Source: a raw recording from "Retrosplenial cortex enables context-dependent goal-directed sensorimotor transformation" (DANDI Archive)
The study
Thirsty head-fixed mice lick for water within 1 s of a 3 ms single-whisker deflection, rewarded under only one of two background noises (alternating every 20 trials); licking after a 10 ms tone is always rewarded. It asks how context changes cortical activity flow from sensation to movement.

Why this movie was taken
One of many sessions imaging task activity, alongside calcium-insensitive controls; not chosen for its content. Awake mouse RD055, left dorsal cortex through cleared skull, widefield; no single cells. GCaMP6f in layer 2/3 excitatory neurons (line inferred): brighter means more population calcium, but blood volume and movement also alter brightness. One dF/F panel, each pixel's 25th percentile subtracted, -1.1% (black) to +3.8% (white), no haemodynamic correction. Anterior right, lateral up, midline at bottom; top right corner is outside the brain. 0-29.85 s, 15 raw frames averaged per frame (0.15 s); 27.8 µm pixels, enlarged 2x. Brown noise (whisker unrewarded): 2.9 s whisker, no lick response; 13.6 s tone, lick ~14.2 s, water; 20.7 and 29.2 s no-stimulus trials, no lick response. Other movements unlisted. Approximate atlas positions (x,y %): whisker S1 (36,42), S2 (34,26), auditory (26,18), tongue/jaw S1 (61,41), M1 (74,52), anterolateral motor (80,66), whisker M1/M2 (70,81), retrosplenial (43,90).

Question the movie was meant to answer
Does cortical brightness change around each event or between events, where, and in what order?

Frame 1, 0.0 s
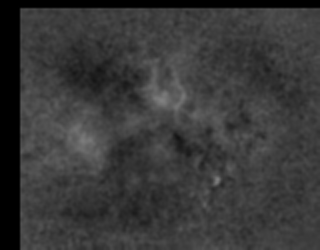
The dorsal cortex of this mouse works as a set of linked areas. Whisker input arrives through brainstem and thalamus in whisker S1 and S2, tones reach auditory cortex, and frontal and tongue/jaw areas help turn sensation into licking. When layer 2/3 excitatory neurons fire, calcium enters and GCaMP6f brightens, so each pixel pools many cell bodies and their processes. In other whisker-detection work, activity spreads from S1/S2 to whisker motor cortex within tens of milliseconds, faster than one 0.15 s frame here. The experiment probes how far the same deflection travels when the background noise says it earns nothing, compared with a tone that always pays.

Before any listed stimulus, the cortex is near its low-activity baseline, with no area strongly engaged. Calcium is perhaps slightly raised in posterior cortex, probably visual territory, and between whisker and tongue/jaw S1, while cortex near the auditory area and S2 and part of the medial posterior cortex sit lower. Such weak patchiness fits ongoing activity of an awake, thirsty animal. The branching lines beside S1 follow vessels, so blood volume or slight brain movement contributes there, and that focus cannot be assigned to neurons alone.

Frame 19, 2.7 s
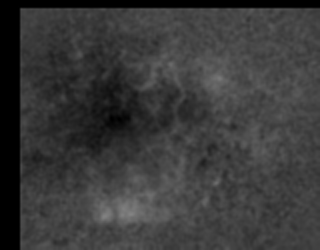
The cortex runs through internally generated or movement-related activity before any listed stimulus. From 0.3 to 0.75 s calcium passes from face S1, between the whisker and tongue/jaw S1 estimates, forward into a band over M1 and the anterolateral motor estimate, as a facial movement might produce. A small focus lights near auditory cortex at the same time, while posterior cortex stays low. The frontal band fades by 1.2 s, and by 1.4 s posterior cortex and S1 have brightened together. A strip at the lateral frontal margin brightens by 1.8 s, and activity centres near tongue/jaw S1 and medial parietal cortex by 2.2 s.

Posterior, probably visual, cortex then jumps by roughly 1% at 2.4–2.6 s and is back at baseline by 2.7 s, so it can switch on briefly without a deflection. Such compact, shifting foci fit firing better than blood flow, but an unlisted whisk, body movement or arousal shift could drive them. At 2.7 s a band beside retrosplenial cortex stays raised, with whisker S1 and its posterior neighbours in a trough. The deflection at 2.9 s will therefore reach a low but unsettled S1, so any later rise must exceed this background.

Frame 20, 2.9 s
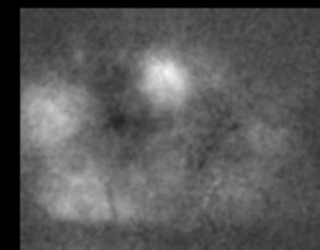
A face area of somatosensory cortex switches on, probably with a movement or an ongoing burst rather than as the whisker response. Within one sampling step calcium rises by almost 3% in a compact focus, the strongest in the field, well anterior and lateral to the whisker S1 estimate, which is only leaving its trough. In other mice a single-whisker deflection first evokes two foci, in whisker S1 and S2 [PMC8285666], and in another session of this mouse they appear near those atlas sites. The focus is therefore in the wrong place for the deflected whisker and belongs more probably to neighbouring face S1. So fast and compact a rise, smooth across the vessels noted earlier, favours neuronal calcium over blood flow.

Posterior cortex rises broadly too, in a lateral and a medial patch that are probably visual areas. It jumped in the same way at 2.6 s, before the deflection, so this rise probably continues the earlier burst. Weaker gains appear near M1 and between M1 and whisker M1/M2. These areas brighten within the same interval, so their order is unresolved, and a facial twitch at about this moment, possibly startled by the stimulus, could drive them together.

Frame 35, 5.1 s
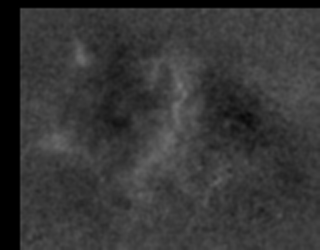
Whisker S1 and S2 now show the likely response to the deflection. At 3.0 s calcium rises by about 0.75% in both, just as posterior cortex falls by 1% or more, so the two can be separated. Whisker S1 holds near 1% until 3.15 s and has halved by 3.3 s, as expected for brief firing to a 3 ms deflection. The gain is no larger than many spontaneous ones, so one trial cannot prove its cause. The stronger face S1 focus also peaks at 3.0 s and is mostly gone by 3.3 s. A frontal patch between M1 and whisker M1/M2 is active at 3.0 s and fades with it, so frontal engagement is brief. M1 stays low through most of the 1 s response window, which fits the absence of a lick response but cannot show that context blocked the signal.

Activity then shifts elsewhere: near auditory cortex and S2 at 3.6 s, toward whisker S1 by 3.8 s, then posterior, probably visual, cortex with weak frontal gains at 4.3 s, and the auditory area again at 4.7 s. This probably reflects ongoing activity or unlisted movement. The former face focus lies below its surroundings by 3.9 s, possibly from reduced firing or from blood volume rising locally after activity. By 5.1 s whisker S1 and M1 lie in troughs, and the remaining bright strand between them partly follows vessels.

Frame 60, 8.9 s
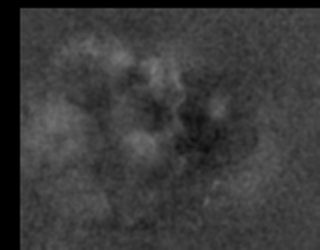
Cortex cycles through strong, spontaneous or movement-related states without any listed stimulus. At 5.7 s calcium rises over the whisker S1 estimate by about as much as after the deflection, while a deep trough opens from tongue/jaw S1 across M1. By 6.3 s the rise has shrunk to a small focus and the trough has eased, and face S1 anterolateral to it is active at 6.9 s. Self-generated whisking or facial movement could drive these areas, so S1 activity alone does not identify a deflection.

At 7.7 s a medial patch, probably limb or trunk S1, brightens together with an intense strip at the lateral frontal margin, lateral to the M1 and anterolateral motor estimates. A body or mouth movement could link them. The strip need not be neuronal, however: it is sharp-edged, lies at the brain's border, and a calcium-insensitive control mouse also changes brightness along this margin when it licks.

By 8.2 s both have faded and S1 through tongue/jaw S1 falls into a deep trough. Reduced firing or increased blood volume could contribute, since equally deep, smooth troughs occur in calcium-insensitive controls. By 8.9 s S1 has partly recovered and posterior cortex is raised, while tongue/jaw S1 remains low apart from a faint spot just anterior to it.

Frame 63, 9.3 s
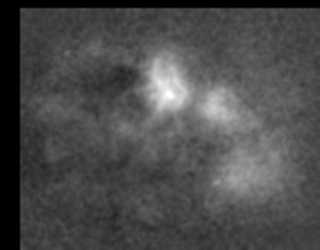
A sensorimotor network of face and frontal areas switches on with no listed stimulus. Within one sampling step, calcium rises sharply in probable face S1, between the whisker and tongue/jaw S1 estimates and lateral to them, while a broader patch rises between M1 and whisker M1/M2. Their order is therefore unresolved. A third focus, just anterior to the tongue/jaw S1 estimate, builds more gradually through 9.3 s from the faint spot at 8.9 s.

The face focus overlaps the one that appeared at 2.9 s, again with a frontal patch. This face and frontal network therefore needs no deflection, which weakens any causal reading of the earlier focus. A facial or mouth movement could explain both: motor cortex helps drive it, and touch and muscle feedback engage S1. An internally generated burst is also possible. The whisker S1 estimate gains far less, S2 dips, and posterior cortex fades, so this is selective rather than global arousal. The fast, compact rise favours neuronal calcium; branching texture in the face focus by 9.3 s suggests vessels or motion now contribute.

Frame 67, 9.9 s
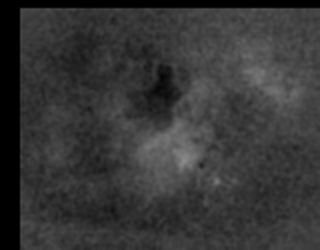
Activity leaves the face and frontal areas and re-forms in neighbouring territory, still without a listed stimulus. The face and tongue/jaw S1 foci lose more than half their signal within one sampling step, as expected when firing stops and GCaMP6f unbinds calcium, while the frontal motor patch fades over about 0.45 s. As they fall, an arc forms from whisker S1 to the cortex medial to face S1, and by 9.9 s it has given way to a medial patch, probably limb or trunk S1. A movement passing from face to body could produce this order, and the spread takes about 0.6 s, far slower than direct axonal conduction.

The strip at the lateral frontal margin brightens at 9.5–9.6 s and then fades. It also rose with a medial patch at 7.7 s, so the two may share a movement, but its place at the brain's border leaves stray light or tissue shift as likely as firing.

Face S1 meanwhile drops into a trough from 9.8 s, deepest where it had been strongest, as it did about 0.9 s after the 2.9–3.0 s focus. This match, repeated, and the vessel-lined edge suggest local blood volume rising after activity, perhaps alongside inhibition.

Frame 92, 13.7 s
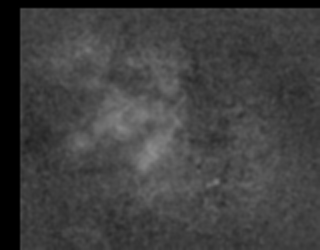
Auditory cortex is modestly active around the 13.6 s tone, but a tone response is not established. Calcium around the auditory estimate climbs from baseline to about 0.7% by 13.5 s, in the interval that straddles the tone, and gains nothing more by 13.7 s. The first spikes should reach auditory cortex within tens of milliseconds, so tone-driven firing could contribute. However, whisker S1, a strip medial to it and posterior cortex are raised too, so ongoing activity or movement may explain the rise. M1 is only weakly raised, and licking has not started.

Until then, spontaneous cycling continued. The face S1 trough shrank until 11.1 s, a slow recovery that fits blood volume. The medial patch re-formed at 11.1 s without the strip at the lateral frontal margin. A compact auditory focus appeared at 11.4 s with no tone, and a general low followed at 11.7 s. Vessel-lined S1 activity from 12.4 s grew by 12.8 s into patches near S2 and whisker S1, an intense focus further medially, probably trunk or hindlimb S1 or parietal cortex, and the frontal strip. The medial focus flared again at 13.1–13.2 s and had faded by 13.7 s.

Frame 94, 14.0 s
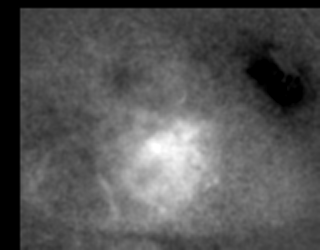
Cortical activity moves into a large body-movement pattern just before the listed lick at about 14.2 s. At 13.8 s medial S1 and the medial frontal cortex begin to rise. Auditory cortex keeps only a faint focus, no stronger than the surrounding rise, so it adds little to the tone reading. By 14.0 s calcium surges across probable limb and trunk S1 into adjoining parietal cortex, far more than in M1, whisker M1/M2 or tongue/jaw S1. The mouse is probably already moving its body or jaw toward the spout, so touch and muscle feedback, along with motor input, could drive this area. In another session this mouse's limb S1 rises in the same way around licks.

The lateral frontal margin meanwhile starts dimming at 13.8 s and falls below the display floor by 14.0 s. So abrupt a loss is hard to explain by inhibition or blood volume. In this mouse's other session and in a calcium-insensitive control, the same margin darkens as licking begins, so jaw or tissue movement is the likely cause and may have started before the tongue reached the spout. New vessel edges near the midline, also seen in that control, support brain movement.

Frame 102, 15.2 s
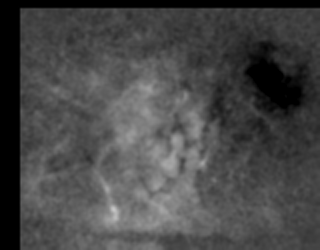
The cortex passes through its largest activity burst so far, around the listed lick, and then winds down. By 14.1 s calcium exceeds the display range across probable limb S1, reaching toward tongue/jaw S1, so limb movement and licking could both feed it. This area was already rising before the lick, so water cannot have started it. The active zone contracts anteriorly by 14.4 s and its signal halves by about 14.9 s, a time course that firing stopping and GCaMP6f unbinding calcium could produce. M1 gains only modestly.

Patches around the auditory estimate peak near 14.25 s, about 0.6 s after the tone; licking or water-delivery sounds, or movement, could activate this area, which is stronger here than at the tone.

By 15.0–15.2 s, dark branching lines divide the former focus, probably dilated vessels absorbing more light, perhaps with brain movement. A calcium-insensitive control mouse develops similar dark branches just over a second after licking, which favours blood. Whisker S1 is mildly raised, while cortex just anterior to tongue/jaw S1 dips. The lateral frontal margin stays below the floor with a fixed outline, favouring sustained movement or optical loss over neuronal silence.

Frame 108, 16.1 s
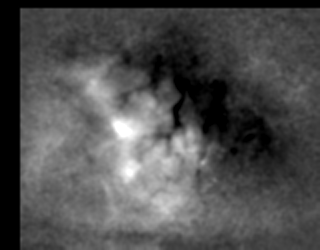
Blood-vessel dilation after the lick burst probably now masks calcium signal in anterior cortex, while posterior sensory cortex engages again. A dark branch beside tongue/jaw S1 deepens and thickens from 15.3 s, and the trough around it spreads through that area into M1 by 16.1 s. This growth, one to two seconds after the burst, fits arterioles delivering more light-absorbing blood. M1 brightened only modestly earlier, so its trough may also reflect inhibition, or blood flow called up by deeper cells that this reporter misses. Low brightness here therefore cannot be read as motor silence.

A calcium focus just medial to whisker S1 builds from 15.3 s to beyond the display range by 15.9 s, joined by a posterolateral patch medial to auditory cortex; a more medial, probably trunk S1 or parietal focus sharpens at 16.1 s. Sustained whisking or body movement could drive this ramp. The lateral frontal strip recovers by 15.9 s, but embossed vessel edges then show brain movement, leaving its cause uncertain.

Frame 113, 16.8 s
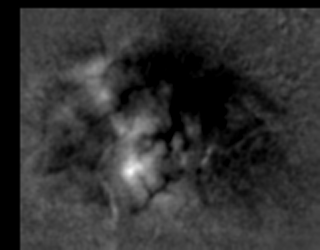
Medial sensory cortex fires one more brief burst, then fades while the blood-related trough keeps growing, so two time scales are now visible. Calcium, building since 15.9 s, peaks at 16.2 s across probable limb and trunk S1 into adjoining parietal cortex, exceeding the display range in places, as the focus medial to whisker S1 weakens. The patch then declines, leaving one focus in probable trunk S1 or parietal cortex by 16.8 s. A body movement or posture change could drive this, since no stimulus is listed.

The trough meanwhile widens steadily, from tongue/jaw S1 into face S1 and toward whisker S1, and M1 stays in it throughout. Dark branches also sharpen through the medial patch, about two seconds after the lick burst, as expected if dilating arterioles absorb more light. A calcium-insensitive control mouse goes through a comparable growth of branches and trough after licking. The patch's fading therefore probably mixes falling activity with masking. Posterior, probably visual, cortex dims unevenly from 16.4 s, perhaps as the shared burst ends. Paired bright and dark vessel edges show that brain movement still contributes.

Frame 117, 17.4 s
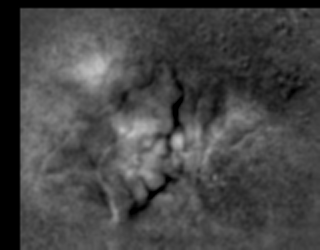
The broad anterior trough lifts while its vessels stay dark, so tissue signal and vessel absorption are now separating. Between 17.0 and 17.4 s, tongue/jaw S1, face S1 and M1 regain roughly 1% of brightness, leaving narrow dark branches posterior to tongue/jaw S1 and toward retrosplenial cortex. Those branches still fit dilated, light-absorbing vessels. The diffuse trough probably reflects blood too, since a calcium-insensitive control mouse forms one in the same territory after licking. Its quick lifting does not separate the causes, because broad changes this fast also occur without a calcium signal. Renewed calcium may add to it, most clearly in a band beside M1, and movement could as well, since embossed edges persist frontally.

A strong, compact calcium focus between the auditory and S2 estimates peaks at 17.1 s, then spreads and weakens by 17.4 s. Lick or water sounds, or movement, could drive it. The probable trunk S1 or parietal focus widens at 17.1 s and drops by 17.2 s, as its burst ends, while cortex medial to whisker S1 stays raised.

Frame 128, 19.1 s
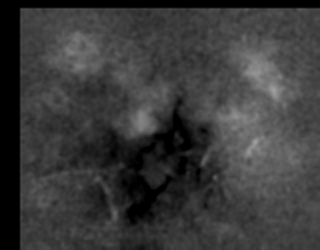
Medial somatosensory cortex goes through one more sustained episode, then shuts down and exposes a deep, probably blood-related trough. From 17.7 s calcium stays high just medial to whisker S1, exceeding the display range at 18.2–18.3 s, while probable limb or trunk S1 stays raised; continued whisking or body movement could drive both. The focus falls sharply by 18.5 s, but the more medial patch persists until 18.8 s before dropping by more than 1.5% within 0.3 s to below its surroundings. Compact loss this fast fits calcium falling, which probably unmasks the extra blood. The dark branches were already clear at 17.4–18.3 s; they look broader from 18.5 s mainly because the tissue between them darkens too.

A small focus medial to whisker S1 flickers back at 18.9 s, so S1 is not silent. As medial S1 fades, the strip at the lateral frontal margin brightens by 18.8 s, after frontal embossing has largely gone, and M1 stays mildly raised. The brain settling back could raise this border as readily as neurons firing, since it darkened with licking. The patch near auditory cortex weakens and shifts posterolaterally, with no listed tone.

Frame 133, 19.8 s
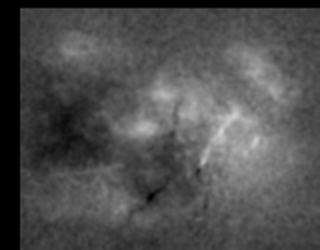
Somatosensory cortex is recovering from its deep trough. Probable limb and trunk S1 brightens step by step over about 0.7 s, while the dark branches around it thin, leaving mainly one short segment toward retrosplenial cortex. Dilated vessels are probably narrowing and absorbing less light, with returning activity adding to the rise.

On top of this slow change, the calcium focus medial to whisker S1 strengthens at 19.2 s, nearly disappears by 19.6 s, then returns by 19.8 s with new patches in probable face S1 and near tongue/jaw S1. Such rapid switching favours neuronal firing, perhaps driven by whisker or mouth movement, since no stimulus is listed.

Posterior, probably visual, cortex splits: its medial part brightens to 19.6 s and then partly fades, while its lateral part sinks, so one arousal signal cannot explain both. The lateral frontal strip stays raised but softens. A thin bright line sharpening beside M1 looks like a vessel losing blood volume or shifting, not an active cortical band.

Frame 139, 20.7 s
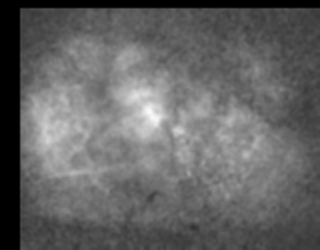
The whisker sensory network engages with no listed stimulus, and posterior cortex follows within a rise across most of the field. At 20.0–20.1 s the foci beside the whisker S1 estimate merge and strengthen, and a separate focus appears near S2. S1 and S2 are reciprocally connected, so whisking could recruit both, although an internal burst remains possible. S1 peaks around 20.3–20.4 s, then contracts to a small focus on its anteromedial side.

The lateral posterior trough, probably visual cortex, fills mainly from 20.3 to 20.4 s, and is brighter than its surroundings by 20.7 s. Returning firing with arousal could do this, but the filling is broad rather than compact, and calcium-insensitive controls show broad rises as fast, so blood clearing remains possible. Medial posterior cortex peaks near 20.3 s and fades slightly, so the two parts again differ.

The strip at the lateral frontal margin dims after 20.4 s. The line beside M1 fades while M1 stays mildly raised, supporting a vessel or motion origin. S1 is therefore already active as the no-stimulus trial begins, showing that high S1 calcium needs no deflection.

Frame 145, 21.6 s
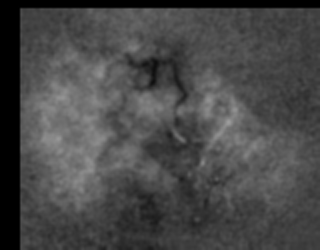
Activity passes from the whisker area to probable limb S1, then collapses, although this trial has no stimulus. The focus beside whisker S1 peaks at 20.9 s and shrinks by 21.0 s, as calcium rises posterior to tongue/jaw S1, near the auditory and S2 estimates, and the strip at the lateral frontal margin brightens. Limb and trunk S1 stay near their peak from 20.9 to 21.3 s, then lose about half their signal in one sampling step, leaving a fading medial, probably trunk S1 or parietal, patch. A movement spreading from whiskers to limbs could drive this sequence. With no lick response listed, this burst, about 60% of the size of the one at 14 s, shows that limb S1 activity is not specific to licking.

From 21.1 s, branches lateral to S1 darken steadily, about a second after S1 activity rose; probably arteries dilating on the side where the middle cerebral artery enters. Limb S1 drops further at 21.6 s, so firing probably stops, with added blood deepening the loss. Thin bright vessel lines from 21.3 s suggest brain movement, leaving the strip's brief rise ambiguous.

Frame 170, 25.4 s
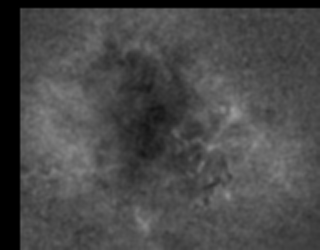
The cortex cycles through weaker, local engagements and then S1 drops out, all without a listed stimulus. The limb S1 trough partly lifts by 22.2 s as calcium gathers just anterior to the whisker S1 estimate, breaking into small foci by 22.8 s and fading by 23.4 s. A posterior patch, probably lateral visual cortex, rises at 24.1 s with a weaker medial patch, then yields to a compact focus at the auditory estimate at 24.8 s. Movement sounds or the ongoing noise could drive that area, which stands out more here, with no tone, than it did at 13.7–13.8 s.

The dark branches lateral to S1 dim only slowly, remaining visible past 24 s, about three seconds after they darkened. That pace fits arteries narrowing again.

By 25.4 s a smooth trough spans whisker S1, much of S2 and probable limb S1, while posterior and frontal cortex stay higher. Reduced firing, perhaps as movement stops, could produce it after only modest S1 activity. The lack of sharp dark vessels does not rule out blood, because smooth, deep troughs also occur in calcium-insensitive controls.

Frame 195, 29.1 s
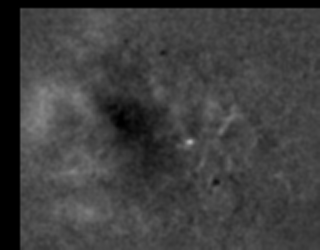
Cortex keeps redistributing activity between sensory, frontal and posterior networks without any listed stimulus, leaving whisker S1 in a trough just before the 29.2 s no-stimulus trial. S1's trough is deepest at 25.5 s, when a band beside the posterior midline, probably medial visual or retrosplenial cortex, lights briefly. Whisker S1 then gains over 1% in one step at 25.8 s as a compact focus, which favours returning firing over clearing blood.

By 26.6 s whisker S1 has dipped again while calcium stays raised in a broad patch between M1 and whisker M1/M2. S1 and medial cortex sink into a second deep trough by 26.9 s, and posterior cortex and S1 rebound at 27.0 s. The frontal patch is joined at 27.3 s by probable limb S1; movement could drive this pairing, though no lick response is listed. Posterior, probably lateral visual, cortex and a focus near the auditory estimate rise at 27.9 s. Frontal and medial cortex then fall as face S1 and the lateral frontal margin brighten near 28.4–28.5 s, perhaps with facial movement.

At 29.1 s a smooth trough lies over whisker S1, from reduced firing, diffuse blood volume or both. The fixed pinpoint bright spot medial to tongue/jaw S1, sharp since 27.3 s, is probably optical or vascular, not neuronal.

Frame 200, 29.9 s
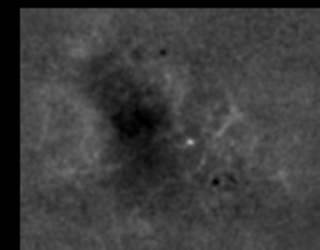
Auditory-area cortex switches on briefly although this trial delivers no stimulus, while whisker S1 stays quiet. Calcium rises faintly just posterior to the auditory estimate at 29.3 s, peaks as a compact focus at 29.4 s and is nearly gone by 29.9 s, as a short burst of firing would produce. With no tone, the ongoing noise, self-made sounds or internal activity could drive it. It is more than twice as strong as the auditory signal around the 13.6 s tone, so that signal cannot be credited to the tone from this trial alone.

The posterior, probably visual, patches fade by 29.3 s, and probable face S1 stays mildly raised. The whisker S1 trough eases slightly at 29.4 s, then deepens and widens toward S2 and probable limb S1. Reduced firing or diffuse blood volume could produce it; its smoothness does not decide, because calcium-insensitive controls form smooth troughs too.

M1 shows no strong engagement, consistent with no lick response. Across the recording the largest surge surrounds the lick, but foci as sharp as those at the deflection arise between events, with no fixed order, so single-trial timing cannot identify stimulus-driven flow.

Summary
Whisker, touch and sound signals reach sensory cortex through the thalamus, and frontal and tongue/jaw areas help turn them into licking. GCaMP6f pools calcium from many layer 2/3 excitatory neurons, but blood volume and brain movement also alter its brightness. In this mouse, cortex kept switching between local and multi-area patterns. At 2.9 s a strong focus appeared in probable face S1 with a posterior rise; whisker S1 and S2 rose modestly one frame later (3.0 s), with M1 low. The face focus returned at 9.0–9.3 s with frontal motor cortex and no listed stimulus. Around the tone, auditory cortex was only weakly active. Probable limb and trunk S1 surged at 14.0–14.1 s, before the lick, and halved by about 14.9 s. Dark vessels and a broad anterior trough followed (16.1 s), as they do in a calcium-insensitive control mouse after licking, while medial S1 kept bursting until 18.8 s. Probable limb S1 surged again at 21.1 s without a lick response. Whisker S1 ended in a trough.

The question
Partly. Brightness clearly changes around events and between them: bursts at 7.7, 9.3 and 21.1 s have no listed stimulus. Around the whisker deflection, face S1 and posterior cortex rise first (2.9 s), probably from movement or ongoing activity. Whisker S1 and S2 follow by about 0.75% at 3.0 s as posterior cortex falls, with only a brief frontal patch. Around the tone, auditory calcium is already raised at 13.5 s and grows no further by 13.8 s; medial S1 then rises before the lick, with only modest M1 gains. Stronger auditory foci at 11.4, 24.8 and 29.4 s have no tone, so causation is unproven. Sampling at 0.15 s cannot resolve S1-to-motor spread, and one trial each of whisker and tone and two without stimulus, under one noise, cannot test context. That needs many aligned trials. In two calcium-insensitive controls, compact one-frame rises are almost absent but broad changes and lick-linked darkening are not, so only compact foci are safely neuronal.

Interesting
1. Limb S1 surges at 14.0 s, before the lick, and again at 21.1 s, at about 60% of the size, without a lick response. It may report body or posture movement rather than licking. Moderately sure. Align calcium to paw, whisker and jaw video, and compare movement-matched trials with and without licks.

2. After the lick burst, the anterior trough lifts by 17.4 s while narrow dark branches persist until about 20 s. Surface arteries and local tissue signal may follow separate time courses. Fairly sure that blood dominates both, because a calcium-insensitive mouse shows branches and trough after licking; unsure how much returning calcium speeds the lift. Add reflectance imaging at two wavelengths and average many licks in control mice.

3. The lateral frontal margin falls below the display floor from 14.0 to 15.2 s, just before and during licking, and brightens at other times with nearly the same outline. Jaw or tissue movement, rather than frontal neurons, may drive it. Fairly sure for the darkening, because it recurs at licks in this mouse's other session and in a calcium-insensitive control; unsure for the brightening. Film the jaw and compare this margin with raw fluorescence.

